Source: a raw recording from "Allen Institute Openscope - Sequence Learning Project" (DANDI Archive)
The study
Head-fixed mice on a running wheel passively watch three 2 s greyscale natural movie clips (A, B, C) while multi-plane two-photon imaging records four visual cortical areas at two depths each. Random-order sessions come before and after training on the fixed sequence A-B-C. The study asks whether cortical neurons come to predict a learned sequence, and whether several areas do so.

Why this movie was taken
It is one of many recordings, not chosen for its content. Awake male mouse 695164 (144 days, Cux2-CreERT2;Camk2a-tTA;Ai93(TITL-GCaMP6f)), three earlier training sessions on record, 31 min into a random-order session. Anteromedial visual cortex (AM), 157 µm deep. GCaMP6f in upper-layer excitatory neurons brightens when a cell fires. Left: fluorescence, fixed contrast. Right: dF/F against each pixel's median in this clip, 0% black to +27% white; flickering speckle is noise. Pixels 1.21 µm; 142 frames, about 0.42 s apart, each averaging 4 raw frames, so faster changes are blurred; smoothed; motion-corrected by the authors. Grey screen starts at 8.8, 16.8, 32.8, 40.8, 42.9 and 52.9 s; clips fill the other 2 s slots. Recorded running speed is 0 to 1 cm/s throughout.

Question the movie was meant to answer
Does fluorescence of cells in this field change during the clip, where and when, and is any change related to the clips or grey screen?

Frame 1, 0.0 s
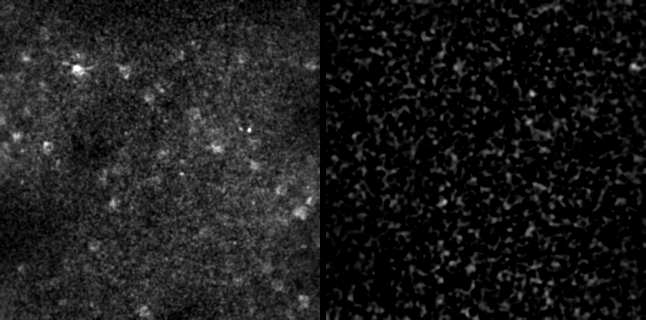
This is a patch of layer 2/3 in AM, a higher visual area, in an awake mouse that is barely moving. Excitatory neurons here combine input from primary visual cortex and other cortical areas with local recurrent input. When one spikes, calcium enters through voltage-gated channels and binds GCaMP6f, which brightens within tens to hundreds of milliseconds and fades over a few tenths of a second, so brief bursts should appear as one or a few bright frames. With this indicator and wide fields, most single spikes go undetected (PMC8060029), so a quiet map does not mean silent cells. The test is whether cells brighten in step with clips or grey screen, or independently of both; random order makes the next clip hard to predict.

Clip B is on screen now, yet the population is mostly quiet. Scattered somata stand out from dim neuropil, and the brightest, with short processes, shows no clear rise above its own median, so its brightness probably reflects high indicator content or resting calcium rather than current firing. A soma cut by the field edge is raised by about 8%, making it a candidate for weak activity, but a single frame cannot establish a transient.

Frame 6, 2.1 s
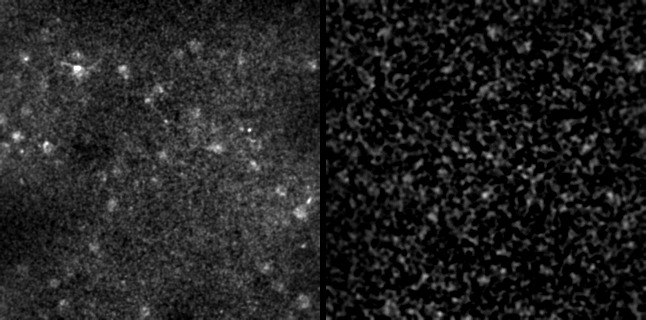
Two neurons fired a burst close to a clip change, while the rest of the population stayed near baseline. By the recorded schedule, clip B ended and began again at 0.8 s. By the frame at 0.8 s, the field-edge soma flagged earlier and a second soma, inside a dark patch that may be a vessel shadow, had both risen sharply, by about 30% and 22%. Both were still bright at 1.3 s. By 1.7 s the second cell had sunk back toward the dark neuropil and the edge cell was only slightly above its median, as expected when firing stops, calcium is cleared and GCaMP6f fades.

The edge cell was already weakly raised at 0.0 and 0.4 s, so some of its firing probably began during the previous showing. The dark-patch cell was not, so its rise could reflect a response to the clip's onset or first images. With 0.42 s averaging and one occurrence, coincidence is also possible. The brightest soma still shows no clear dF/F rise, supporting the earlier reading that brightness alone does not mark firing.

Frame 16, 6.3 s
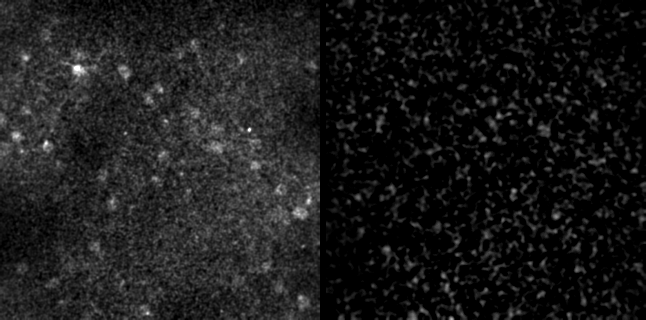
The neuron in the dark patch, apparently the same cell that fired near the 0.8 s clip change, fired again around the next one. Its soma rises by about 15% at 2.9 s, just after the switch from clip B to C at 2.8 s, and has mostly sunk into the noise by 3.4 s, so this was probably a short burst followed by calcium clearance. Two bursts about one clip apart strengthen the case for a response to clip onset or early images. However, the cell shows no matching rise at 5.0 s, after clip C restarts at 4.8 s. Since it fired at one onset of B and one of C but skipped a second C, preference for one clip cannot explain it. Dependence on the preceding clip, or unreliable responses, as is common in upper-layer cortex, would fit better.

At 3.4 s a different cell, cut by the field edge, brightens; it is stronger at 3.8 s and gone by 4.2 s. Otherwise the population stays quiet. The slightly darker dF/F map at 6.3 s is field-wide, so a small imaging change is as likely as reduced firing.

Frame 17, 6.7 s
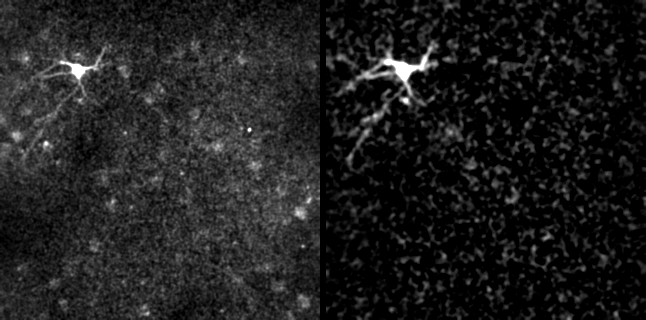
The brightest neuron, with no comparable event until now, has fired what is probably a strong burst of spikes. Within one frame its soma saturates the dF/F scale and its dendrites light up in several directions, one reaching roughly 130 µm from the soma. The likely mechanism is spikes travelling back from the soma and opening voltage-gated calcium channels throughout the arbor. Dendritic spikes or synaptic calcium entry could add to this, but the frame is too slow to show where the signal began. A compact bright spot beside the soma may be another dendrite crossing the plane or a separate structure.

This fits the earlier reading of a quiet, indicator-rich cell, and high indicator content would help reveal thin dendrites. No other soma clearly rises, so movement or a general brightening is unlikely. The burst falls at the switch from clip C to clip A at 6.8 s, but 0.42 s averaging cannot separate the end of one clip from the start of the next, or from spontaneous firing.

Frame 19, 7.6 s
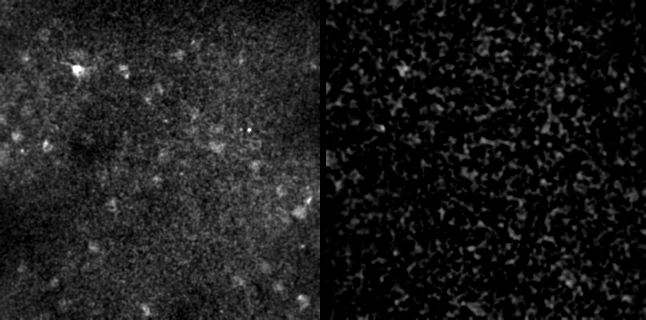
The neuron's burst has ended, and its calcium is being cleared, from the thin dendrites first and the cell body last. By 7.2 s the long dendrite and most other branches have sunk into the noise, while the soma and the base of one dendrite still saturate the dF/F scale. By 7.6 s the soma is only slightly above its median. Thin dendrites have more membrane per volume, so pumps and exchangers can empty them faster. Their smaller rise would also reach the noise sooner, and saturation hides when the soma began to fall, so the order alone does not prove faster dendritic clearance.

The compact spot beside the soma disappeared with the dendrites, which favours a branch of this cell over a separate structure. The rapid return suggests a brief burst rather than firing sustained through the clip that began near 6.8 s. No other soma clearly joins in, so one cell's event still cannot be tied to the clip change.

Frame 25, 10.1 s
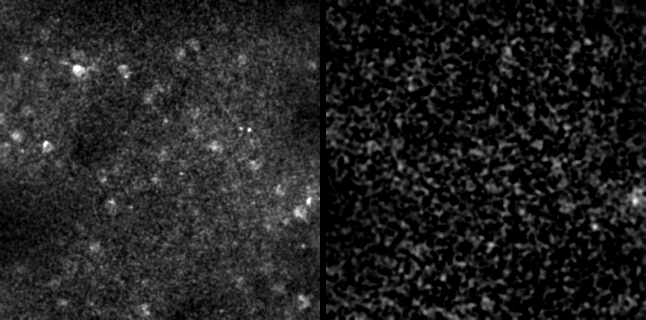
A neuron cut by the field edge fired a brief burst about 1.2 s into clip A, well away from any clip change. Its soma jumps by about 46% at 8.0 s, is still at 25% at 8.4 s, and is almost lost in the noise by 8.8 s, as expected for calcium clearance after a short burst. A preference for one moment of the clip or spontaneous firing could both explain it.

The brightest neuron, which had fallen close to baseline at 7.6 s, rose slightly again at 8.0 s and was quiet by 8.4 s. A second, weaker discharge of a few spikes is more likely than slow recovery, because residual calcium would only fall.

The grey screen, from 8.8 s, recruits no clear somatic response at its onset. By 10.1 s, well into grey, a small bright body beside a large soma near the opposite edge rises modestly. It could be a small cell or a process, and its activity is possibly spontaneous, but one frame is not enough. The faint field-wide brightening may reflect neuropil activity or a small imaging change.

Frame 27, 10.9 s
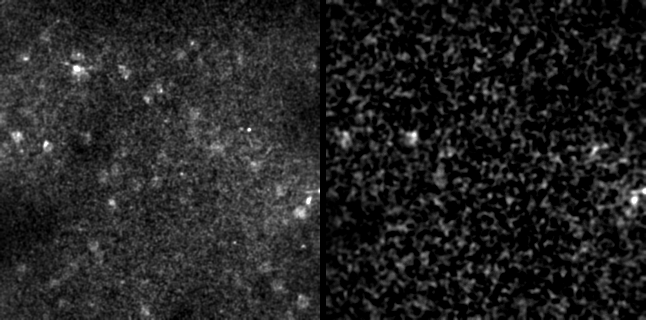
Several neurons fire as the grey screen gives way to clip A at 10.8 s. At 10.9 s the dark-patch soma, apparently the same cell that fired near 0.8 and 2.8 s, rises sharply again, and a soma toward the same side rises more weakly. The dark-patch cell stayed silent at grey onset, so this third match, now with a third clip, favours a response to clip onset, though it missed the changes near 4.8 and 6.8 s and the averaged frame cannot fix the order.

The small body beside the large opposite-edge soma now brightens strongly, along with a thin process running to the field edge, while the large soma itself barely changes. The body's rise at 10.1 s had mostly faded by 10.5 s, so it was probably active twice, first during grey; the clip cannot explain both.

Also during grey, at 10.5 s, a short neurite lit up and was fading by 10.9 s. No soma beside it clearly rose, so a local dendritic event or a branch of an out-of-plane neuron is possible.

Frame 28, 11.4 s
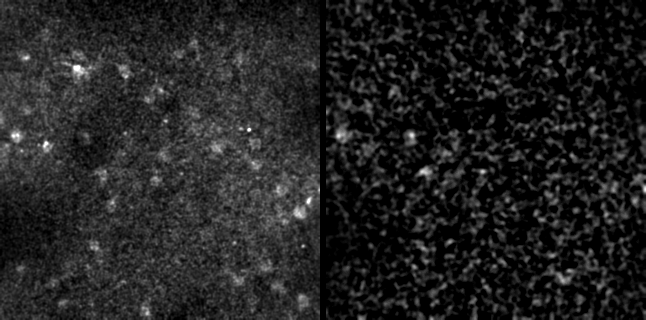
Activity from the clip onset is fading in some neurons while others join, so the cells follow different time courses rather than one synchronised volley. About 0.6 s into clip A, the dark-patch soma is dimmer but still above its median, consistent with a short burst near onset and calcium clearance. The weaker soma beside it, toward the same edge, is at least as bright as before, so it probably kept firing or started later. A third soma, just beyond the dark patch, now rises; it could prefer slightly later images or receive delayed recurrent input, but one event fits chance too. A fainter rise over another soma, farther down the field, needs a further frame.

The small body beside the opposite-edge soma has fallen to less than half its peak, and the process at the field edge is fading too, though it remains the brighter of the two. They could be parts of one cell with different clearance, or two cells. The short neurite has gone dark, as expected after a brief calcium event.

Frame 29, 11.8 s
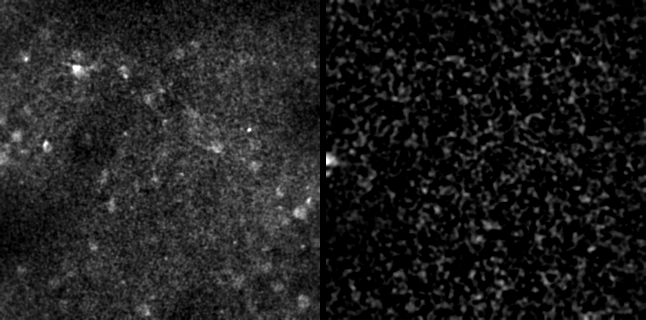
The group of neurons active after the clip onset has fallen silent, and about 1 s into clip A a different neuron fires. The dark-patch soma, its weaker neighbour toward the field edge and the third soma beyond the patch have all sunk into dF/F noise, as has the faint rise farther down the field. Their calcium was cleared within about one frame, so these were probably brief bursts rather than firing held through the clip. The bright spot at the opposite edge has gone too.

The new burst comes from a soma cut by the edge on the dark-patch side, raised by about 19%. It sits exactly where the edge-cut neuron fired at 8.0 s, about 1.2 s into the previous clip, which was also A. Two bursts at nearly the same moment of the same clip point to a preference for those images, though two events could still be chance. Tissue movement is an unlikely cause, since the field barely shifts and no other soma brightens with it.

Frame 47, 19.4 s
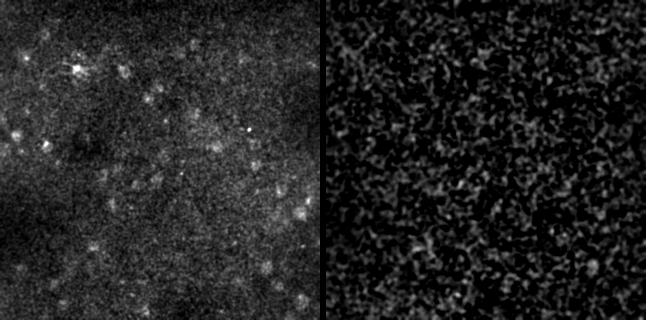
Neurons fire one at a time through the next clips while the rest of the population stays near baseline. The edge-cut neuron peaks at 12.2 s, about 1.4 s into clip A, and a soma farther down the field rises briefly at 12.6 s. The strongest event comes from a compact soma that is barely visible at rest. It rises at 14.7 s, at the change from clip A to C at 14.8 s, peaks at about 37% from 15.1 to 15.6 s, and is back in the noise by 16.4 s. A rise held for more than a second suggests repeated spikes rather than one brief burst. Its neighbours do not join in, which fits sparse upper-layer firing. A response to the opening of C or spontaneous firing could explain this single event.

The dark-patch cell shows no rise at 13.0 s, just after clip A restarts at 12.8 s, although it fired when A followed grey. Clip identity alone therefore cannot explain its responses.

Grey onset at 16.8 s recruits only a weak local rise near 17.2 s, about 11%. By 19.4 s, with clip B on, dF/F is slightly higher across the field. Neuropil activity could contribute, but so could a small focus change.

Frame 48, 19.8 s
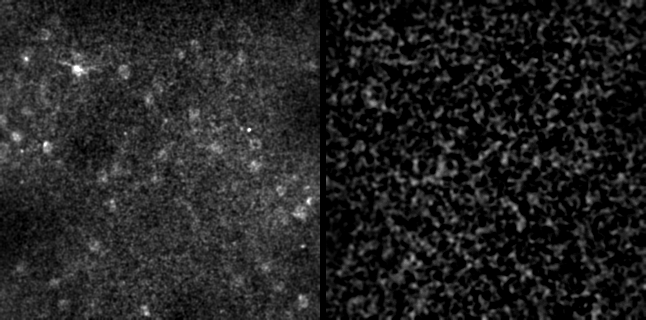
The population stays near baseline about 1 s into the clip that followed the grey screen, with no neuron firing a burst like the one at 15.6 s. The modest rise over one soma at 19.4 s is gone by 19.8 s, too weak and brief to count as a confirmed event.

Two faint candidates appear. A short, elongated streak in the middle of the field rises slightly, with a matching thin line in the raw fluorescence, so it may be a stretch of dendrite with calcium entering from a local event or from spikes in an out-of-plane soma. A dim ring-shaped soma near the brightest neuron also rises weakly; the ring fits GCaMP6f filling cytoplasm around a dark nucleus. Both are close to the noise. Several other somata look more ring-like than at 19.4 s without a clear dF/F rise, so a small focus shift could also explain them. Neither can yet be tied to the clip.

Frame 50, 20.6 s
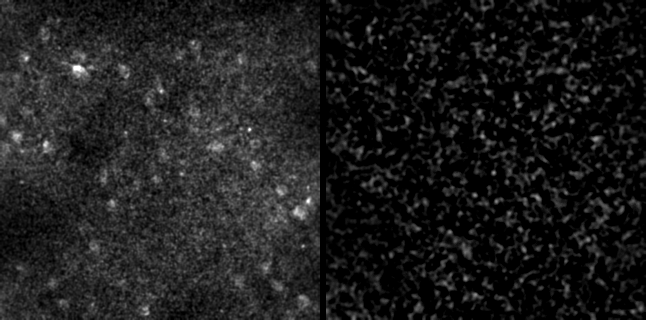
One neuron beyond the dark patch fired a brief burst about 1.4 s into clip B, which followed grey. Its soma rises by about 15% at 20.2 s, with a weaker glow extending toward the neighbouring soma, and both are back in the noise by 20.6 s. A few spikes followed by calcium clearance is the likely cause. The weaker glow could be a dendrite of the same cell or modest firing by its neighbour. A faint rise at this spot at 19.8 s may have been the start of the event, but it was hardly stronger than the speckle.

This is not the third soma that joined in at 11.4 s: that cell is the neighbour, about 17 µm away. Adjacent neurons therefore fired in different clips, which fits each cell having its own image preferences, though one burst apiece also fits spontaneous firing.

The streak and the dim ring-shaped soma flagged at 19.8 s did not persist, so neither is a confirmed event. dF/F has also fallen slightly across the field, from reduced neuropil activity or a small focus change.

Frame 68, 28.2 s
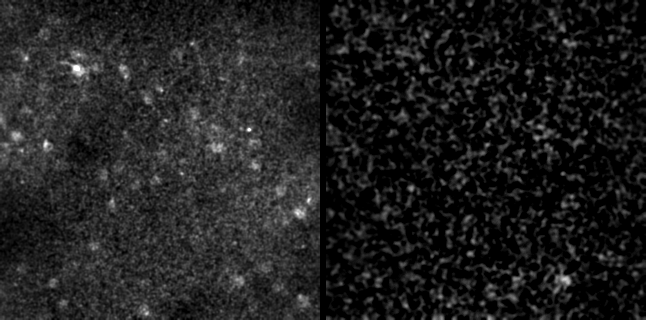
Four clip changes in a row bring several strong, separate bursts, each from a different cell. At 21.0 s, about 0.2 s after clip A replaces B, the dark-patch neuron fires again, by about 40%, its largest rise so far, and falls to 11% by 21.5 s. It stays silent after the changes at 22.8, 24.8 and 26.8 s. The 24.8 s clip is also A, so the same opening images do not always drive it. A mid-field soma then rises modestly at 21.5 to 21.9 s.

At 23.6 s, about 0.8 s into clip C, another neuron near the brightest one bursts by about 39%, with calcium also filling the start of several dendrites, probably because spikes spread back from the soma. It is at baseline by 24.0 s.

A normally dim soma farther down the field fires at 26.1 s, about 1.3 s into clip A, recovers, and fires again at 27.8 s, about 1 s into clip B, fading by 28.2 s. It appears to be the cell that rose at 12.6 s, also late in A. Late images could drive it, but its burst in B shows that it is not exclusive to one clip. No two of these cells burst together, as expected for sparse upper-layer firing.

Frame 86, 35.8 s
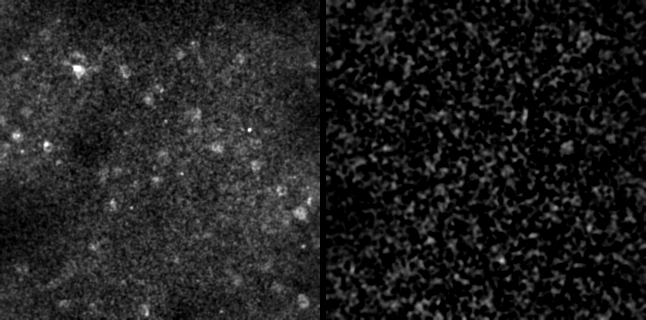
The population stays near baseline for the rest of the clip run, through the 32.8 s grey screen and into the next clip. The soma that fired at 27.8 s fades through 28.2 and 28.6 s and is lost in the dF/F noise by 29.0 s, consistent with a few spikes followed by calcium clearance. The dark-patch cell stays silent at the onsets of clip C at 28.8, 30.8 and 34.8 s.

Switching to grey recruits no clear somatic response between 32.8 and 34.5 s. Together with the earlier grey onsets, this suggests that losing the movie drives few of these cells strongly, although brief or weak responses could be missed.

About 1 s into the following clip, at 35.8 s, a faint compact patch rises among the somata in the middle of the field. It could reflect a few spikes or local neuropil input, but it barely exceeds the speckle and has no distinct bright soma beneath it. dF/F is also slightly higher across the field than at 30.7 s, from more neuropil activity or a small focus change.

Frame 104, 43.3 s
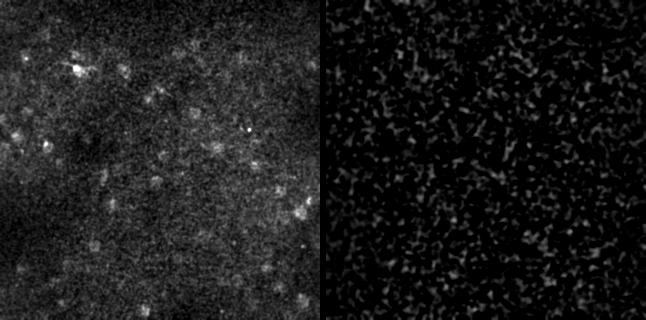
A scatter of modest firing events spans two clips and the switch to grey at 40.8 s, each in a different place. At 36.2 s a small spot near the short neurite of 10.5 s flashes for one frame. At 37.9 s a neuron cut by the edge opposite the dark patch rises, about 1.1 s into clip C. During clip A the edge-cut neuron on the dark-patch side rises weakly at 39.1 s, and the soma farther down the field fires at 40.0 to 40.4 s. That is 1.2 to 1.6 s after onset, close to its phase in the A clip of 24.8 s, which favours late images of A as a drive.

At 40.8 s the soma just beyond the dark patch that joined in at 11.4 s brightens by about 18% and is back in the noise by 41.2 s, as expected for a brief burst. Averaging cannot tell whether it fired to the clip's last images or to grey.

At 42.1 s, well into grey, the large opposite-edge soma rises weakly as a ring, because its nucleus lacks GCaMP6f, together with the small body beside it. The body was active at 10.1 and 10.9 s without this soma, so the pair may be two cells. No clip is on screen, so this firing was probably spontaneous or a delayed response to grey. A fainter mid-field rise follows at 42.9 s, as a second grey period starts.

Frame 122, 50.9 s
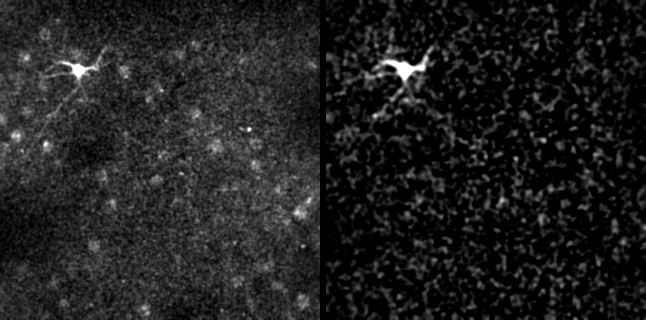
The brightest neuron has fired a second strong burst after more than 40 s without a comparable event. At 50.9 s its soma and proximal dendrites saturate dF/F, and the long, thin dendrite running toward the field edge lights up again. This repeat supports the reading that spikes spread back from the soma and let calcium in through the arbor. The other somata stay near baseline, which argues against movement. This burst falls as clip C gives way to B, and the first as C gave way to A, so the opening of one incoming clip cannot explain both. The closing images of C could, but most other C endings left the cell quiet, so two events could be chance.

Earlier, two other neurons fired strongly in the clip C that followed grey. The neuron cut by the edge opposite the dark patch rises from 45.4 s, peaks at 45.9 s, about 1 s into the clip, and fades by 46.7 s. It also fired near 1.1 s into C at 37.9 s, so a preference for those images is possible. A mid-field soma then bursts by about 35% at 46.7 s, in the last images of C, and is almost recovered at 47.1 s. Its sharp one-frame rise suggests a short burst. At 43.8 s, during grey, a small spot flashed for a single frame.

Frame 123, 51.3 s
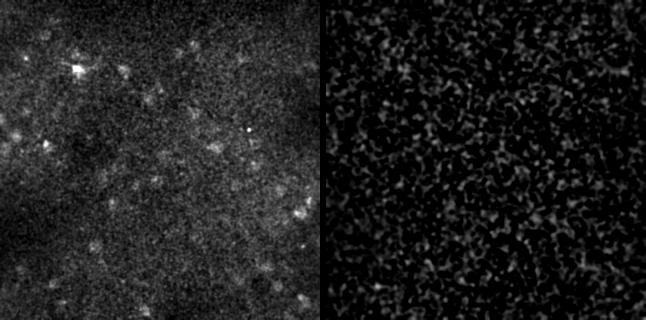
The brightest neuron has stopped firing, and its calcium signal has almost returned to baseline within one frame. At 51.3 s the dendrites are lost in the dF/F speckle and the soma keeps only a small residue, about 9% where it had saturated the 27% scale. Raw fluorescence is back to the resting soma with short stubs of process. This burst was therefore brief, with no sign of firing sustained into clip B.

The fall is faster than after the first burst, when the soma still saturated dF/F one frame later. Fewer spikes, or spikes that ended earlier relative to the 50.9 s frame, could explain this. If firing had already ended, it may have begun during the last images of clip C.

No other soma, including the dark-patch cell, clearly rises about 0.4 s after the change to B.

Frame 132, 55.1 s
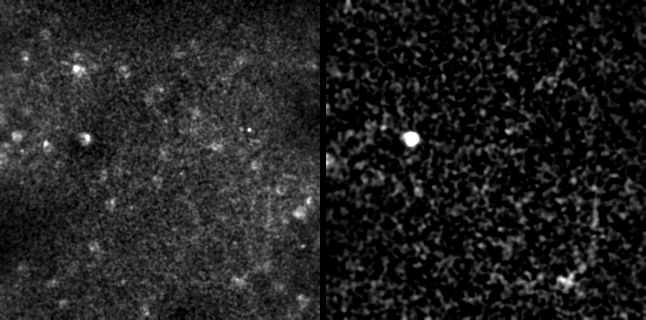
The dark-patch neuron fires strongly again as clip A replaces the grey screen. It shows no rise at 53.0 or 53.9 s, during grey, nor at 54.7 s, then climbs by about 64%, its largest rise yet, at 55.1 s, about 0.2 s after the change at 54.9 s. This fifth match, after those near 0.8, 2.8, 10.8 and 20.8 s, strengthens the case for a response to clip onset or early images. Three of the five, including the strongest, are onsets of A that followed grey or B; onsets of A that followed A or C left it silent. What came before may therefore matter as much as the clip itself. Another soma, farther down the field, rises with a thin line nearby, possibly its dendrite, and the edge-cut soma on the dark-patch side brightens more weakly.

Earlier, a mid-field soma rose modestly at 52.2 s, late in clip B, and stayed raised until about 53.4 s. A small spot toward the opposite side rose by 53.0 s, near grey onset, peaked at 53.4 to 53.9 s at about 31%, and had mostly faded by 54.7 s. Its firing, in a small soma or a dendrite, could be a response to grey, a delayed clip response or spontaneous.

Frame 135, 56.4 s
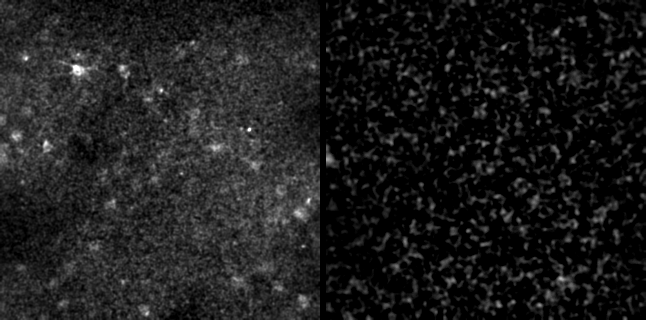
Several neurons active after the onset of clip A at 54.9 s follow separate time courses, again arguing against one shared volley. The dark-patch soma falls by about half per frame through 55.5 and 56.0 s and is lost in the noise by 56.4 s. This stepwise fall fits a strong burst near onset followed by calcium clearance, possibly with a few later spikes.

The soma farther down the field instead builds to its brightest, about 25%, at 56.0 s, 1.1 s into the clip, so it probably kept firing as the images changed. The edge-cut soma on the dark-patch side peaks at the same time, about 19%, and remains raised at 56.4 s. It also fired strongly 1 to 1.4 s into the A clips of 6.8 and 10.8 s. The farther soma also fired late in the A clips of 10.8, 24.8 and 38.8 s. Recurrence in one clip, at roughly one phase, makes tuning to late images of A more likely than spontaneous firing for these two cells, though neither responds to every A.

A third, normally dim soma near the field border brightens sharply only at 55.5 s, as expected for a short burst; a single event cannot be assigned.

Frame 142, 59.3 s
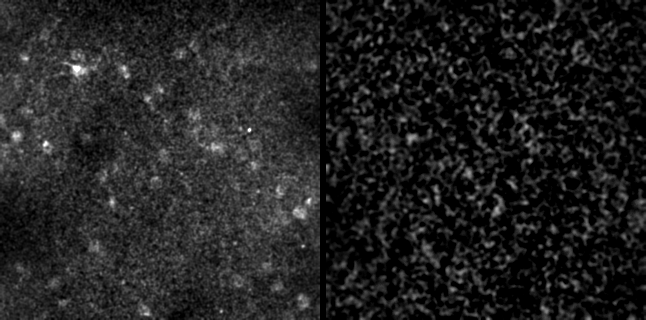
The dark-patch neuron fires again as clip B gives way to C, after sitting out the previous change. Its soma stands out of the dark neuropil by about 16% at 58.9 s, the time of the change, and is less raised by 59.3 s, as expected for a short burst followed by calcium clearance. It showed no rise at 57.2 s, after B replaced A at 56.9 s. This sixth match means it has now fired at onsets of all three clips and missed others of all three, so preference for one clip is not enough. Every match followed clip B or grey and none followed A or C, which suggests that recent visual history gates the response, although some B and grey predecessors also failed. Frame averaging still allows firing in the last images of the outgoing clip.

The small spot that was active during the grey screen brightens again, more weakly, at 57.2 to 58.1 s, with clip B on screen, so it is not tied to grey. The edge-cut soma was back in the noise by 56.8 s, and no other soma joins in clearly. A small elongated spot seen only at 58.5 s may be a brief dendritic event. The higher field-wide dF/F at 59.3 s could be neuropil activity or a small focus shift.

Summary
In layer 2/3 of AM, excitatory neurons combine input from primary visual cortex and other areas with local recurrent input. Spikes admit calcium, GCaMP6f brightens, and clearance then dims it. Over a minute of near-stillness this population fired sparsely: most somata stayed at baseline while single cells gave bursts, usually gone within about a second. The dark-patch neuron fired at clip changes at 0.8, 2.9, 10.9, 21.0, 55.1 and 58.9 s. The edge-cut soma on its side fired about 1 to 1.4 s into clip A at 8.0, 12.2 and 56.0 s. A soma farther down the field fired in four A clips (12.6, 26.1, 40.4, 56.0 s) and once in B (27.8 s). The brightest neuron burst at 6.7 and 50.9 s, filling its dendrites with calcium, probably because spikes spread back from the soma. Other strong single bursts came at 15.1 to 15.6, 23.6 and 46.7 s. A small body beside the opposite-edge soma was active during grey (10.1, 42.1 s) and at a clip onset (10.9 s). Cells sharing an onset followed different time courses rather than one volley.

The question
Yes, for a few cells. Fluorescence changes in scattered somata at different times, and some changes follow the recorded schedule. The edge-cut soma rose in at least four of seven A clips and in no B, C or grey period; the soma farther down rose in four of seven A, one B and no C or grey. Shuffling the clip labels rarely gave such bias (under 1 in 1,000 for each, uncorrected for choosing active cells). The dark-patch neuron fired at onsets of all three clips and missed others of each, so it is onset-related but not tuned to one clip. Across the whole field, the first 1.2 s of clips was about 0.7% brighter than the first 1.2 s of grey (shuffle p about 0.01), which suggests a small neuropil response. Grey onset recruited no clear somatic response at 8.8 or 32.8 s and only a weak one near 17.2 s; rises at 40.8 and 53.0 s are ambiguous, and activity at 10.1 and 42.1 s came well into grey. Single bursts could be visual or spontaneous. Sequence prediction is not tested here.

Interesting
1. Every dark-patch burst followed clip B or grey (6 of 11 such clip onsets), and none of 13 clip onsets after A or C drove it. Recent visual history, through adaptation or contrast with the last images, may gate its onset response. I noticed this pattern afterwards, so I am unsure of it. Sorting every onset in the session by preceding clip would test it.

2. Two cells at separate places preferred later parts of clip A, yet both skipped some showings, including the one at 20.8 s. In primary visual cortex, neurons also respond to a movie in brief episodes with stable timing and variable gain (PMC8397750). I am fairly confident of the A bias, less of what gates it. Trial-by-trial traces with pupil and eye position would show whether state or gaze explains the misses.

3. The brightest neuron's bursts fill its arbor with calcium, one dendrite for roughly 130 µm, yet the dendrites went dark within about half a second. Both fell as clip C ended, but most C endings left it quiet. I am confident that soma and dendrites brightened together, but not about where the signal began. Faster line scans along the dendrite with somatic recording would show the order.

